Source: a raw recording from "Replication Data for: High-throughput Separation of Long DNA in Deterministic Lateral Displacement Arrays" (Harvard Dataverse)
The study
The authors pump stained DNA of different lengths through PDMS micropillar arrays (deterministic lateral displacement). Each pillar row is shifted slightly sideways, so particles above a critical size should be pushed across the array while smaller ones follow the flow. They vary DNA length, concentration, pressure and device. There are no cells or enzymes; transport is passive.

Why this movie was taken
It is one of a set comparing two devices with different row shifts (1/50 in device 1, 1/20 in device 2) at several pressures. This one shows device 2 at its outlet, at a listed 200 mbar (about 1700 µm/s in the gaps, inferred). The sample is purified phage T4 DNA (166 kbp), 2.3 µg/mL, in 0.9x TE with Pluronic, fed in along one side beside DNA-free buffer. Grey is widefield fluorescence of YOYO-stained DNA; pillars (pitch about 12 µm) are unstained. Flow runs bottom to top (inferred). 40x, about 0.4 µm/pixel (inferred). 220 consecutive frames, 51.7 ms apart, exposure 50 ms, from 54.28 to 65.61 s of a 120 s recording; flow start unknown. DNA crosses several pillar pitches per frame, so moving molecules blur and apparent motion may be aliased. Smoothed, fixed contrast, gamma 0.7.

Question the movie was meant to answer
Where across the array width does the DNA travel near the outlet at this pressure?

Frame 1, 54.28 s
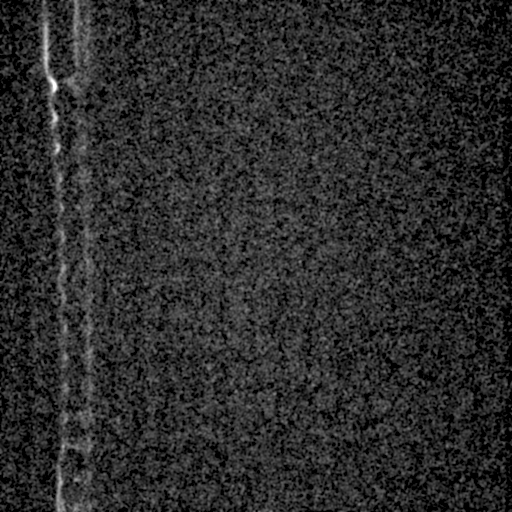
The system is a passive sorter for DNA. Purified phage T4 molecules (166 kbp), made visible by YOYO, are carried by pressure-driven flow through unstained pillars, each row offset by 1/20. Such long DNA relaxes into a coil on the micrometre scale, and flow can stretch it. In pillar arrays generally, a particle smaller than the critical size zigzags with its streamline, while a larger one is bumped sideways at each row, along the tilted post columns. A coil is soft, so its effective size may depend on shear. The experiment asks where across the width T4 DNA ends up near the outlet at 200 mbar.

Here the DNA is confined to two narrow lanes, in the second and third gaps from one side wall. The faint background outlines both walls and about sixteen post columns, and no DNA lanes stand out in the other gaps. Only the most upstream rows in view step sideways together, by roughly one part in twenty, and they step away from this wall going downstream. Bumping there should carry large coils towards the opposite wall, so the confinement argues against sustained bumping and for DNA that stayed near its feed side, which is out of view. In the last eleven rows the columns instead fan out to meet a comb of solid outlet bars, which bends the stronger, beaded lane towards the edge and into its smooth final stretch. Faint links between the lanes in the stepped rows suggest some crossing. Each exposure spans several pitches, so the lanes are blurred paths, not molecule shapes.

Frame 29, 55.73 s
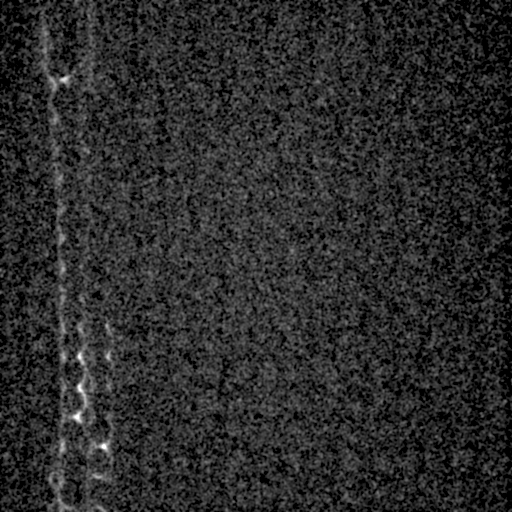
T4 DNA reaches the outlet in uneven packets, not as a steady stream, and it stays within a few gaps of the same edge. The brighter stretches run about six to nine posts, roughly the distance flow should carry DNA in one exposure, so each is probably a compact molecule or cluster smeared along its path. They appear in the inner lane at 55.00 and 55.47 s, and only past the array's end at 55.26 s.

Within the final rows each lane follows its post column. The lanes' edgeward lean there comes from the columns fanning out to the outlet comb, so it is not a sign of bumping. Some DNA crosses upstream, in the rows that step sideways: at 54.75 s one path passes from the outer lane into the next gap inward, switching sides between successive posts. Now DNA occupies a third gap upstream and on into the final rows, with bright cross-links. Since the stepped rows lean away from the edge, flow should leak edgeward between successive posts. Edgeward crossings would then be ordinary zigzag steps, while an inward one is less expected and may be several molecules sharing an exposure.

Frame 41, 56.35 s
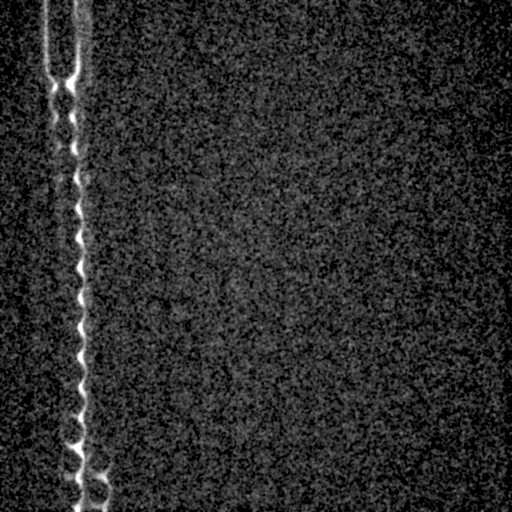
T4 DNA still leaves near the same edge, but successive packets take different lanes. A packet spread over three gaps passes at 55.78 s, the outlet signal shifts between neighbouring exit paths within tenths of a second, and now most DNA follows one inner lane past about 14 posts. That is about twice the distance inferred for one exposure, so this streak is probably several molecules in a train, or faster flow than estimated, rather than the single compact molecule I suggested for the shorter streaks.

Along the final rows, this lane leans towards the edge with the fanning post columns. Cross-links keep returning to nearly the same upstream rows at 55.94, 56.14, 56.25 and now, where side paths seem to join the main lane. These are the rows that step away from the edge, so part of the flow must pass edgeward between successive posts there. That steady sideways flow explains the recurrence better than purely random slipping. Beyond the array, the paths spread and run straight along the solid bars of the outlet.

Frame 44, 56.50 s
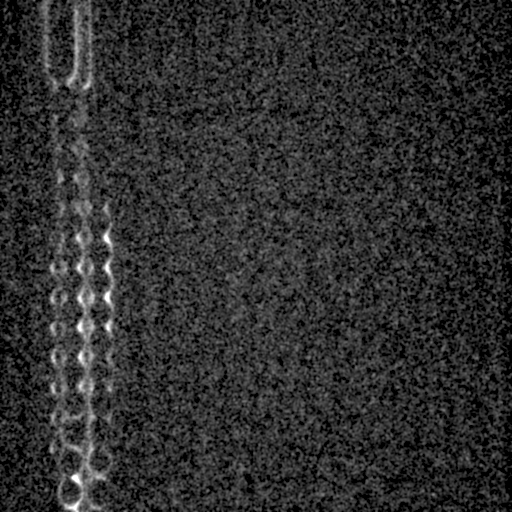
A train of T4 molecules clears the array and a more spread-out packet follows, so lane choice differs between packets a fraction of a second apart. The train's tail moves downstream by roughly six posts per frame, emptying the single lane into the outlet, and the front of the new packet then advances about five. Unless aliasing misleads, this is near the estimated flow speed, so the 14-post streak at 56.35 s was more likely a train than unusually fast DNA.

The new packet occupies three neighbouring gaps well into the array and outlines both sides of successive posts. Several molecules passing on different sides explain this best; a molecule hooked on a post should stay put, and the outlines do not. The DNA is still near the same edge but spread over one more gap, as expected if its molecules follow different streamlines. Cross-links again appear only in the upstream rows that step sideways, as flow leaking between successive posts would produce, though crowding within a packet could also push molecules sideways.

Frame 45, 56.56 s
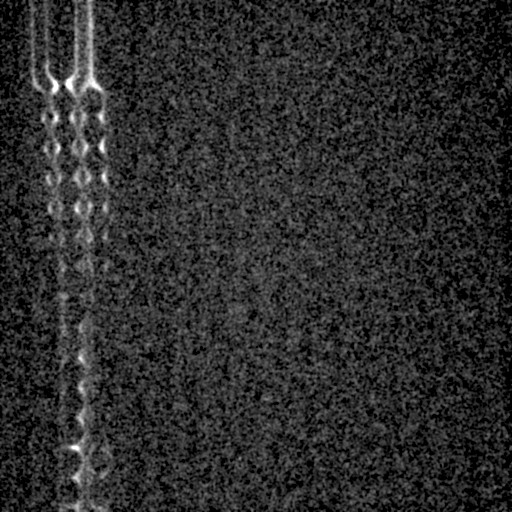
The spread-out packet of T4 DNA now leaves the array without merging into one lane. Its tail has moved downstream by about five posts, matching the earlier estimate, while its three lanes lean together towards the edge because the last post columns fan out to the outlet. Over so few rows, the coils keep their relative positions, as expected if they follow the pillar columns rather than focusing further.

Beyond the last posts the DNA runs in four narrow exit paths, three of them close to those used one frame earlier. The innermost lane bends into one of these at the final row. This supports outlet geometry, more than the molecules themselves, setting the exit positions: the paths run beside solid bars, two paths to each channel.

A new packet follows about five posts further downstream than the bright DNA seen upstream before, now mostly in one lane. Side paths still appear in the same stepped rows with less DNA present, which favours the array's own sideways flow there over crowding but does not prove it.

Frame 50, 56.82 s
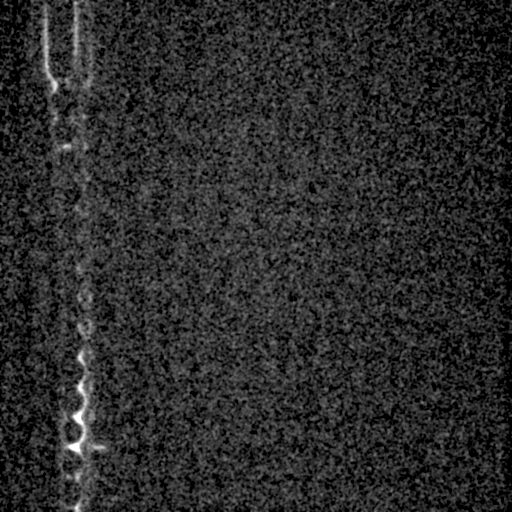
T4 DNA has cleared most of the visible array, and another packet is entering upstream, so delivery remains intermittent. After the three-lane packet left, the next train kept mainly to one inner lane through the final rows, advancing roughly five to seven posts per frame. A smaller group then followed the outer lane, and one frame later the outer exit path brightened. The exit paths stay in the same few positions whichever packet uses them, further support for outlet geometry.

DNA keeps looping around single posts in the same upstream rows, yet little continues downstream in the third gap. Many side paths I called lane changes may therefore be detours that rejoin the main lane. The side arms lie in the spaces between successive posts, where flow is probably slow. A short segment also persists over two frames in one such space near the array's end, with little DNA nearby. Brief retention there is possible, but successive molecules could look the same.

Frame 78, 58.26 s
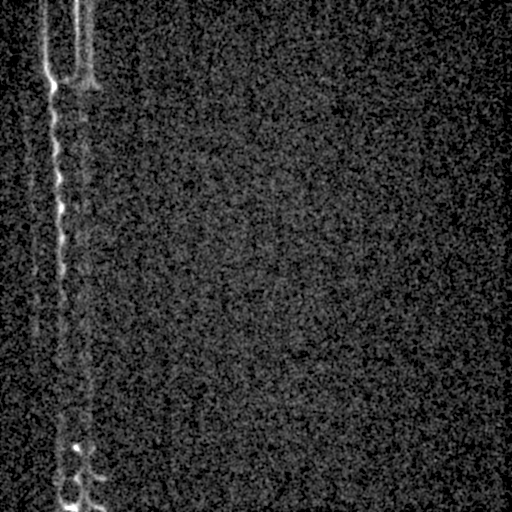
T4 DNA still travels beside the same edge, and its lanes now span about four neighbouring gaps, with the rest of the width lacking visible DNA. A dense train filled the inner lane at 57.85 s. Now a bright packet fills the outer lane over the last six or seven posts, about one exposure of travel, so it is probably a compact molecule or cluster. Beyond it lies a faint lane one pitch nearer the edge, seen earlier in this interval too; both lean edgeward with the fanning post columns. The earlier picture of two or three lanes was therefore too narrow.

Loops around single posts remain confined to the stepped upstream rows; at 57.28 s DNA arcs around one on its far, third-gap side. Faint third-gap DNA nevertheless runs on through the final rows around 57.45, 57.9 and 58.21 s, so not every excursion rejoins the inner lane there. The final rows have no sideways step, so DNA that enters them in the third gap should stay in it. Bright spots recur in one inter-post space with little DNA ahead. Local slowing could explain them, but so could packets caught as exposure ends.

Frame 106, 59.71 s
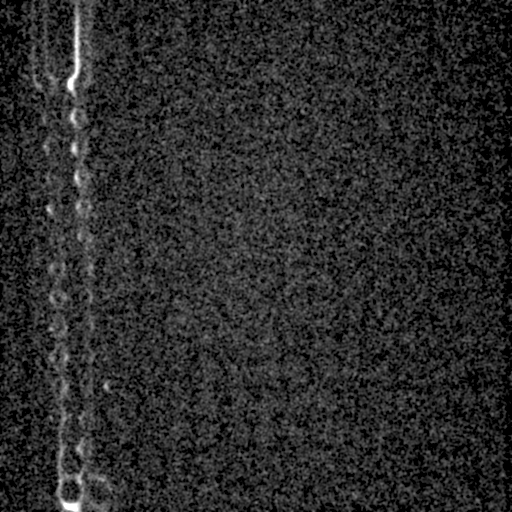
T4 DNA keeps arriving in bursts, and most of it now travels in the inner lane rather than the outer one that was brightest at 58.26 s. A bright train entered this lane around 58.5 s, and by 59.0 s a gap had opened behind its tail. The DNA now leaving follows the same lane into one exit path. All lanes stay within about four gaps of the edge, so the position across the array is steady overall even though lane choice varies.

At 59.25 s faint DNA again continues downstream in the third gap, so some molecules leave the stepped rows before being carried edgeward into the inner lane. The spread of about one gap inward is therefore probably a matter of which streamline each molecule follows.

The small loops in the outer lane seem to line up with the spaces between successive posts. Slow flow or crossing there could produce them, as could several molecules passing on either side. An isolated spot in the third gap hints at brief retention, but one exposure cannot show it.

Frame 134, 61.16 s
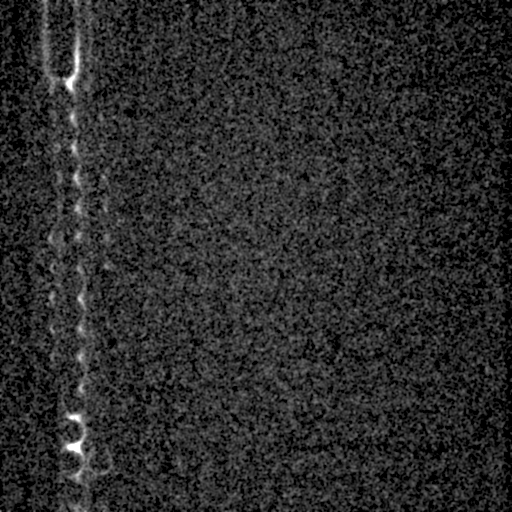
T4 DNA is still delivered in bursts beside the same edge. A dense train filled the inner lane at 59.97 s, and the densest one of the interval followed it there from 60.64 to 60.80 s. The load had thinned by 60.90 s, and the inner lane now carries most of the DNA again, leaning edgeward with the fanning columns.

From 59.97 s onward, side arms keep returning to the same three successive inter-post spaces, on whichever side the DNA passes. Their brightness does not track the load: they stayed modest while the densest train passed and are very bright now with far less DNA. Packets caught as an exposure ends should fall at varying rows, so that explanation, which I offered at 58.26 s, now looks weak. These spaces lie in the rows that step away from the edge, where DNA close to a post can be carried slowly edgeward between it and the next. No damaged or fouled post is needed; brief retention remains possible.

Faint DNA now also occupies the third gap over several rows well downstream, so a little of it still reaches the outlet one gap further in. No lanes appear across the rest of the width.

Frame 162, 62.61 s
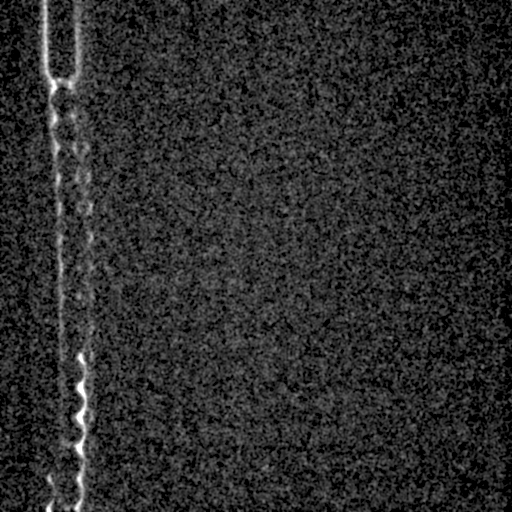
T4 DNA stays within the same few gaps beside the edge, but the load moves between lanes. The densest inner-lane train of the interval passed at 61.52 to 61.58 s, another long one left the array around 62.1 s, and delivery fell away by 62.35 s. Now a weaker outer lane drains into the outermost bright exit path while a compact packet enters the inner lane upstream.

That packet passes the stepped rows that often show side arms, yet sends almost nothing into the spaces between their posts, as did the train at 61.89 s. Side arms were clear at 62.35 s with far less DNA. Entry therefore probably depends on how close each molecule runs to the posts, as expected if only a thin layer of the flow passes sideways there.

At 62.14 s and now, the inner lane contains paired strands that bulge apart between rows and pinch together again. DNA is probably using both sides of one gap, and at 62.14 s the strands left by separate exit paths. Position within a gap may thus help choose the exit, alongside outlet geometry.

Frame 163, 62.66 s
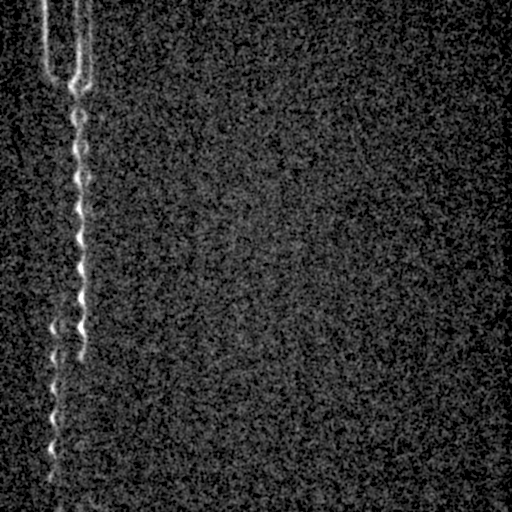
Two T4 packets advance along separate lanes, and each new streak begins almost exactly where the previous one ended. With almost no dark time between exposures, that is what one compact molecule or tight cluster per lane would produce. The inner packet covers about nine posts and reaches the exits, while the outer one covers only about five. My five to seven posts per frame therefore looks too narrow a range. The slower packet probably runs closer to post surfaces, though an unseen mixture of molecules could also change streak length.

Along the outer lane, the DNA is bright at repeated bends and faint between them. Brightness in a blurred path reflects time spent, so the DNA probably slows at each bend and speeds up through the narrow gaps.

The DNA that was draining from the outer lane has cleared the final rows. Faint loops beside the inner lane's last few posts, and its two exit paths, suggest a little extra DNA ahead of the packet. The DNA stays beside the same edge.

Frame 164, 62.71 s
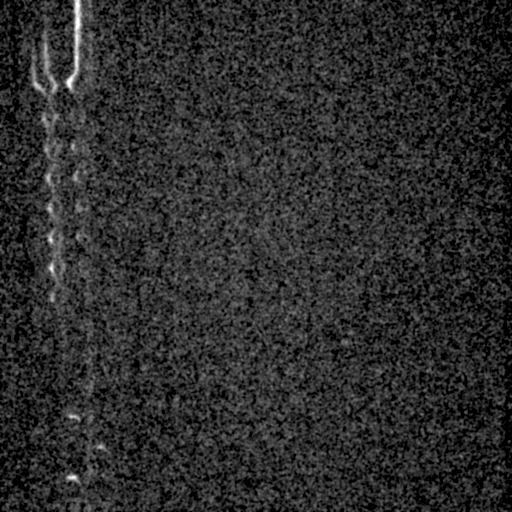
The inner T4 packet has left the array, and the outer one has reached the exits. The bright inner streak now starts at the last posts, overlapping its previous front by a post or two, so it is probably a stretched molecule or several together rather than one compact point. It takes a single exit path.

The outer packet spans about seven posts plus part of two exit paths, and is fainter. It therefore no longer looks slower, weakening my idea that it hugs post surfaces. Strands on both sides of its lane suggest more than one molecule, possibly separating at the exits.

Upstream, short arcs light up in three inter-post spaces on alternate sides of a barely visible lane. All three were dark or nearly so one frame earlier, so these are probably brief, slow detours rather than lasting retention. DNA stays near the same edge.

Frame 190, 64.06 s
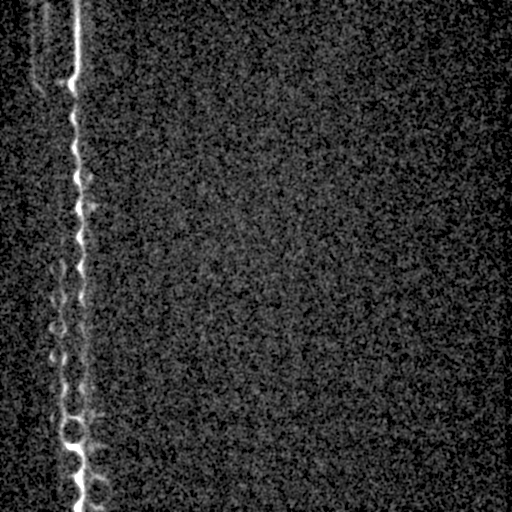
T4 DNA still arrives in bursts and leaves beside the same edge, after a nearly DNA-free lull from 62.77 to 62.87 s. DNA ringed one upstream post brightly at 62.92 s and wrapped part of it at 63.39 s, with little connected DNA either time. Freely carried DNA should smear over several posts per exposure, so some molecules probably slowed or briefly hooked there. The ring was not bright at 63.18 or 63.59 s, so lasting capture is unlikely. This revives hooking, which I set aside at 56.50 s. That post is not special, since its neighbours in the stepped rows are ringed or partly ringed too, as at 62.97 s. The sideways step of these rows, rather than one faulty post, probably slows DNA and lets it pass on both sides.

Now a dense packet in the inner lane turns edgeward just before that post and outlines both its sides, while fainter DNA occupies both lanes downstream. DNA may therefore split there, with some carried edgeward, the direction in which flow should leak through these rows. A separate train is leaving through the inner lane, along the fanning columns.

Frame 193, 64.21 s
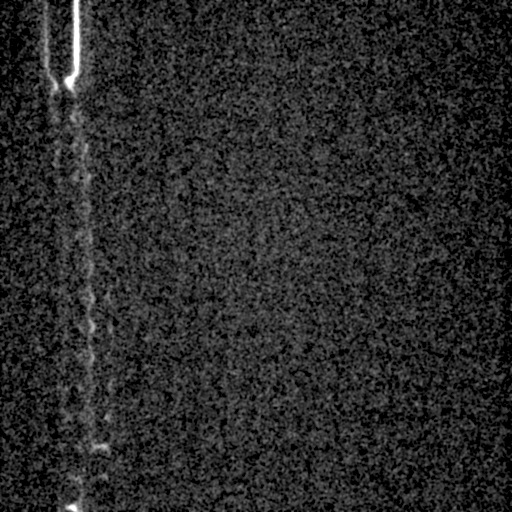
A dense T4 train passes through the inner lane and clears the array, leaving dim stragglers. At 64.11 s it fills that lane from far upstream to the exit, and the post ringed at 64.06 s is no longer ringed. If the packet split there, as I suggested, only a small part moved edgeward, consistent with the much fainter outer lane that then brightened a neighbouring exit path. The train's tail advances about four posts, then about nine. DNA held up by the upstream posts could explain this, though different molecules may form the two tails.

DNA occupies the same third-gap inter-post space in all four exposures, brightest at 64.16 s and still visible with little around it. This strengthens slow flow or brief retention there, but successive molecules remain possible. The stragglers bend along the opposite side of the inner gap from the train, so position within a gap varies. DNA remains near the same edge.

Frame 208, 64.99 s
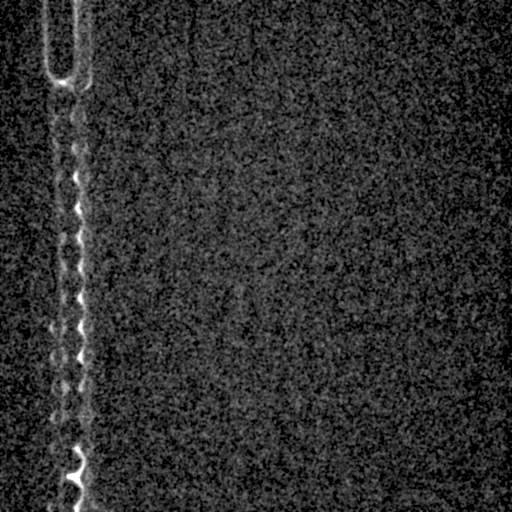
T4 DNA passes from one inner-lane packet through a near-empty lull to a denser train, with some transfer edgeward upstream. At 64.32 s DNA rings a post between the inner and outer lanes. From 64.42 to 64.52 s a ring then appears on three successive posts, one further downstream in each exposure, while almost no other DNA is present and what there is follows mainly the outer lane. One molecule creeping about a post per frame, against about eight for DNA in the lanes, would explain this, although successive molecules could look the same. The rings are gone by 64.63 s, so slow passage or brief hooking in the stepped rows remains more likely than lasting capture.

The next train fills the inner lane to the exits by 64.83 s, while a faint lane nearer the edge at 64.73 s again shows the wider spread. Now a gap of about two posts separates this train's tail from a following packet, and weaker DNA beads along both sides of the outer lane.

At the last row, a bright bridge joins two exit paths in a U, around the blunt end of the solid outlet bar between them. DNA probably slows and divides there, or a molecule is briefly draped across the bar. This supports outlet geometry setting the exits. DNA remains beside the same edge.

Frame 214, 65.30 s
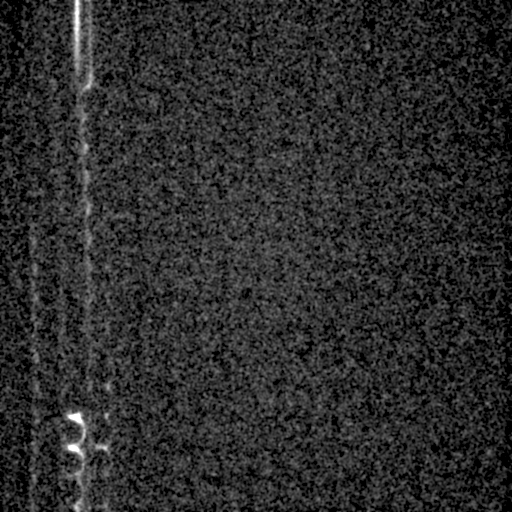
T4 DNA empties from the inner lane in two bursts, and part of it transfers edgeward upstream. At 65.09 s a bright hook links the inner and outer lanes; the outer lane then lights up at 65.14 s and drains through the outer exit path at 65.20 s. This is the best support so far for lane switching in these rows, though the molecules cannot be traced individually.

A second train leaves by 65.25 s, and faint stragglers now follow the other side of the inner gap into a neighbouring exit path. This again suggests that position within a gap helps choose the exit.

Behind them, bright DNA bulges into two successive inter-post spaces. Its front has advanced only about one post since 65.25 s, and the same two spaces were bright at 65.04 s. Local slowing or brief hooking fits, but a newly arriving molecule could look the same. Faint edgeward and third-gap signals keep the DNA within about four gaps of the edge.

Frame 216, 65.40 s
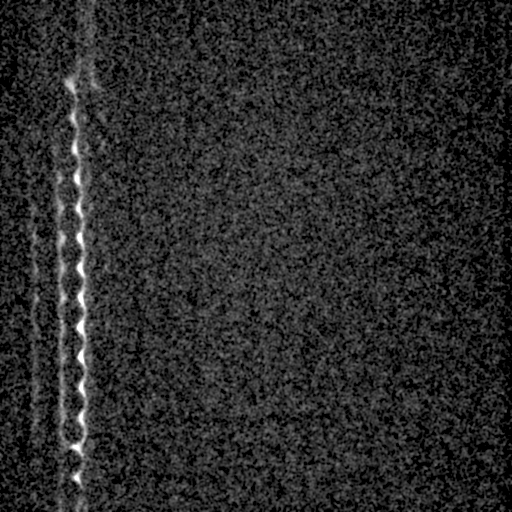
T4 DNA that lingered in the upstream inter-post spaces is now released, and it splits between the inner and outer lanes. At 65.35 s it rings the two successive posts that border those spaces, which are still bright. Now the outer lane starts abruptly at the first of these posts, joined to the inner lane by a curved arm, with only faint outer-lane signal upstream. This is the clearest support yet for lane switching there, though separate molecules could be taking the two sides. The transfer is edgeward, against the lean of the stepped rows, as a zigzag step would be and a bump would not.

The inner lane is bright over about 13 posts and its front has advanced roughly eight or nine since 65.35 s, so a train is more likely than one molecule. Local slowing or brief hooking, followed by release, fits this sequence; lasting capture does not. The DNA is brightest at edgeward bends in the inner lane, where it probably slows.

Third-gap spots seen at 65.35 s have nearly gone, so they too were transient. A faint edgeward lane persists, and DNA remains near the same edge.

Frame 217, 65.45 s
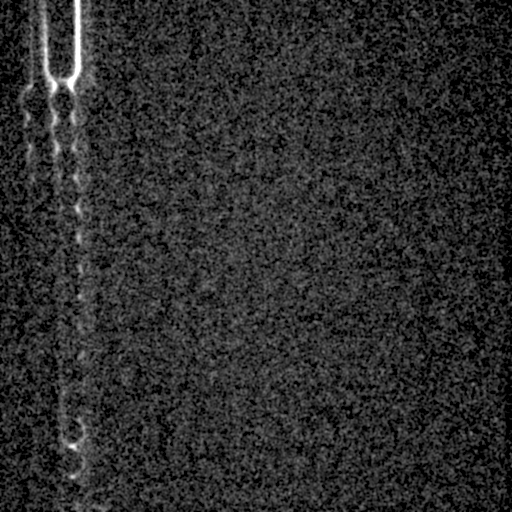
T4 DNA that split between lanes upstream now reaches the outlet still separated, so nearby lanes feed different exit paths. The inner and outer lanes drain into two bright paths that diverge at the last row, and the faint edgeward lane takes a third. The outer and edgeward streaks begin about where each previously ended, consistent with a compact molecule or cluster in each covering roughly eight or nine posts per exposure. A faint bridge joins the bright exits, so the U at 64.99 s may also have come from two lanes parting around a blunt structure rather than a draped molecule.

The inner train leaves dim stragglers, visible mainly at the bends, where they probably slow. Upstream, DNA curls around one post and arcs past the next, still brightest in the same two inter-post spaces. Release at 65.40 s was therefore probably incomplete, although newly arriving molecules remain possible. DNA stays confined near the same edge.

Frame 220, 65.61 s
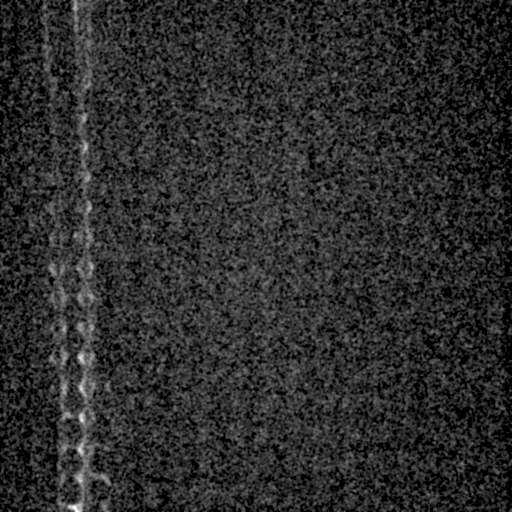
T4 DNA clears the outlet in a thinning burst, lingers briefly upstream, then spreads through both lanes again. By 65.51 s the bright exits had dimmed and little DNA remained between. One upstream inter-post space stayed bright from 65.45 to 65.51 s; at 65.56 s the next space downstream lit instead. Another stayed bright from 65.56 to 65.61 s. Freely carried DNA should cross several posts per frame, so slow flow or brief hooking is probable, although successive molecules remain possible.

At 65.56 s a bright U again joined two exits with only faint DNA feeding it, so slowing or draping at the blunt end of the outlet bar becomes likelier than two full lanes simply parting.

Now both lanes show paired strands that bulge and pinch, so DNA is probably using both sides of each gap, and a hook upstream reaches the third gap. The DNA ends the movie within about four gaps of one edge. The stepped rows lean away from that edge, so this confinement fits DNA that follows the flow on its feed side better than sustained bumping, although the feed itself is out of view.

